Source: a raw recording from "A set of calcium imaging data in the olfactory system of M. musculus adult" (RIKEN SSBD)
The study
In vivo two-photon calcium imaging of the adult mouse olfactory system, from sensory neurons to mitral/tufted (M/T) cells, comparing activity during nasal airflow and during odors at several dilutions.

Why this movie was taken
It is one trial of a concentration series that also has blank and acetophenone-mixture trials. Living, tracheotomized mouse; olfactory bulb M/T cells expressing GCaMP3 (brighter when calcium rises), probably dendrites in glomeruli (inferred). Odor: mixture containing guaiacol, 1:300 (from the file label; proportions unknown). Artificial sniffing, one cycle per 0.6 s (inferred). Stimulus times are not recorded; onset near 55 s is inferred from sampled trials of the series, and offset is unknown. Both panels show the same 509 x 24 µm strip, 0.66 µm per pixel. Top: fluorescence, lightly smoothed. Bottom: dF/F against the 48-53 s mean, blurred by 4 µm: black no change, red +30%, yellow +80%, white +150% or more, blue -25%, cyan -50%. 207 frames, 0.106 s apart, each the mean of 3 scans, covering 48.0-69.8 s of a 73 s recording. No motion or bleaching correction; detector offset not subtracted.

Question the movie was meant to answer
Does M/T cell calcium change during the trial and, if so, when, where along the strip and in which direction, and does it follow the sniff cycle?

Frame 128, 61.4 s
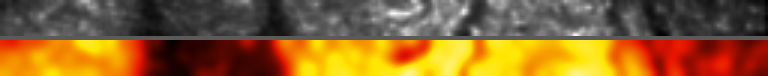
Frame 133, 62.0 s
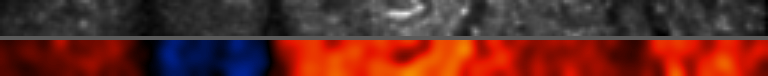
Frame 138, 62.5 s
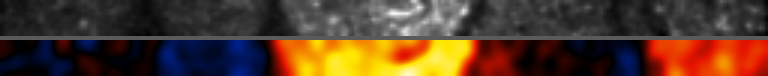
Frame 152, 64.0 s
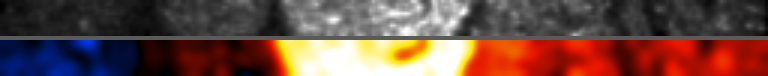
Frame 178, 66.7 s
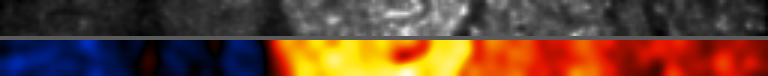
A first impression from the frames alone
Second wave of sniff-locked excitation after most odor responses have collapsed. Seen: the middle territory falls to about +37% at 62.0 s, then climbs one step per sniff to about +136% at 64.0 s and is still near +42% at 69.8 s. The far-end patch and the patch beyond the bright structure fall to near baseline first, so this is not simply general odor re-delivery. From the notes: the wave is absent with guaiacol nine times more dilute and small with acetophenone at 1:300. Inference: very sensitive receptors, or their terminals, may be over-driven by high odor (for example by depolarization block or strong adaptation) and recover as residual odor thins. This would give a non-monotonic dose response that plays out in time. A circuit off-response is the main alternative. The sniff-locked steps favour continued nasal drive over pure rebound, but do not prove it.

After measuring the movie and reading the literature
Strong odor leaves a second, sniff-paced response
In one mouse, one smell-processing territory fell nearly quiet for one or two sniffs after a strong odor apparently ended and then became active again in time with sniffing, in both strong-odor trials examined (strongly in one, weakly in the other) and in neither weak-odor trial nor the no-odor trial.

The cause is untested: there is no odor trace, no flow-stop trial, no receptor recording and no repeat of any condition. What is clear is the response itself. In one mouse, one glomerular territory of the olfactory bulb falls nearly quiet after apparent odor offset and then becomes active again in 2 of 2 trials at 1:300, in 0 of 2 weaker trials and 0 of 1 blank.

With guaiacol, gray-derived fluorescence change rises from 0.70 at 61.97 s to 2.35 at 62.71 s against a pre-odor SD of 0.036, fills the territory and stops at its borders. Acetophenone gives a smaller, shorter version. Motion, duplicate frames and saturation do not explain it: the dimmest 40% of pixels show the same wave. Averaging three scans blurs timing within a sniff but cannot make such a wave.

The return follows the 0.598 s sniff rhythm, so some input continued. Its peaks come later in the sniff than during the same odor: -138 to -88 ms for guaiacol and -92 to -10 ms for acetophenone. The guaiacol shift of about 48 ms survives comparison at similar brightness, though drift of up to about 30 ms limits it. Because strong odor gives earlier peaks than weak odor here, the shift suggests weaker drive than during the pulse. The far-right territory keeps responding to every sniff through the gap, which suggests that odor remained and corrects the impression that everything else collapsed.

Several measurements count against leftover odor as the whole story. It does not predict a gap. Guaiacol's wave phase still implies drive at least as strong as at 1:2700, yet the left territory, which responds well at 1:2700, stays silent, and the dark territory is not suppressed as it is at that dose. Adaptation or inhibition must be added. Receptor overdrive is not a sufficient rule either: the middle fades little extra with acetophenone but returns, whereas the left fades most and does not. A valve-related dip and second pulse remains plausible, because the large step falls at 62.4-62.7 s in both strong trials and the patch re-rises in 4 of 4 odor trials.

The source paper could not be opened and may plot this trace. The nearest paper opened, PMC8474650, reports on and off responses in 28 of 500 M/T glomerular measurements. The possible addition is a strong-dose-only, multi-second sniff-locked return with a phase shift, in two trials of one mouse. I rate it a real observation, a new case of a known kind, with mechanism open.

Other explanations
1. Delivery artefact: valve closing gives a clean-air dip, then dead-volume odor or a second lower pulse (about 30%; it overlaps residual drive but makes the gap instrumental). For: the large step occurs at 62.4-62.7 s in both 1:300 trials although their pre-odor sniff phase differs by about 0.2 s; patch re-rises in 4 of 4 odor trials. Against: far-right shows no gap; left shows no second response although it responds in all 4 odor trials. Different sensitivity or adaptation could explain both.
2. Receptor overdrive or depolarization block lifting as odor thins (about 20%; overlaps residual drive). For: middle fades more in guaiacol 1:300 than at weak dose (gray 3.52 to 1.92, dimmer pixels; weak doses to about 2.8). Against: middle fades little extra in acetophenone 1:300 (to 2.5) yet has a wave; left fades most there (+0.90 to +0.38) and has none; nor does block explain quiet after offset. No receptor signal was recorded.
3. Circuit off-response or release from inhibition, airflow as the sniff-locked input (about 15% as sole cause). For: on-plus-off M/T glomeruli are known; patch re-rises, and dark rebounds in 2 of 2 weak trials. Against: middle has 0 of 2 rebounds at weak dose despite similar preceding excitation, and scant airflow modulation (0.02-0.04 before odor).
4. Mixture: a fast-clearing component antagonizes a persistent one. Untestable; proportions unknown.
5. Motion, focus, bleaching, splice or averaging (under 3%): see a check, 11 and 36 checks.

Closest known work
Nearest opened: PMC8474650 (Storace and Cohen 2021). 28 of 500 two-photon M/T glomerular measurements had on and off responses, 2 of 500 off only; such dynamics were not seen in inputs. Same: post-odor response in M/T glomeruli after an on response. Left as possibly new: the strong-dose-only, multi-second sniff-locked return with a phase shift, in 2 trials of 1 mouse; not described in passages read.
Passages opened:
PMC6397952: some M/T cells respond to concentration decrements; concentration steps, not a return after a gap.
PMC4219419: mitral cells occasionally show off responses; none in almost 1000 external tufted cell-odor pairs.
PMC11908152: non-monotonic M/T dose responses across trials, stated not to be rapid adaptation.
PMC3578271: off responses in juxtaglomerular cells.
PMC8059884: glutamate onto M/T cells can decay slowly after offset, compatible with persistent drive.
PMC8369031: cites Lecoq 2009 as the exception to monotonic receptor input (PMC6666444 unavailable).
PMC3610170: apparent offset responses from sniff bursts; unlikely here because the 0.598 s rhythm persists.

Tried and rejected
- Motion, duplicate frames and saturation as cause. Source frames average 3 scans (0.106 s, about 5.6 samples per sniff): this blurs within-sniff timing equally in all trials but cannot create a seven-second, one-territory wave. The 24-um strip covers only part of each territory, so out-of-strip activity is unseen.
- 'All other responses collapse first': false for far-right.
- 'Extra decline during odor predicts a wave': fails for left and is weak for middle in acetophenone 1:300.
- Guaiacol wave as replay of the 1:2700 pattern: left and dark do not match it.
- Dark re-suppression after acetophenone 1:300 (-0.17 at 62.39 s): blank also dips to -0.12; not relied on.
- Phase drift from -73 to -13 ms within guaiacol's wave: largely flat (-88, -85) with wider windows and blank-derived clock, so a continuing drift before 67.6 s is not claimed.
- Searches for depolarization block gave no direct mammalian match.

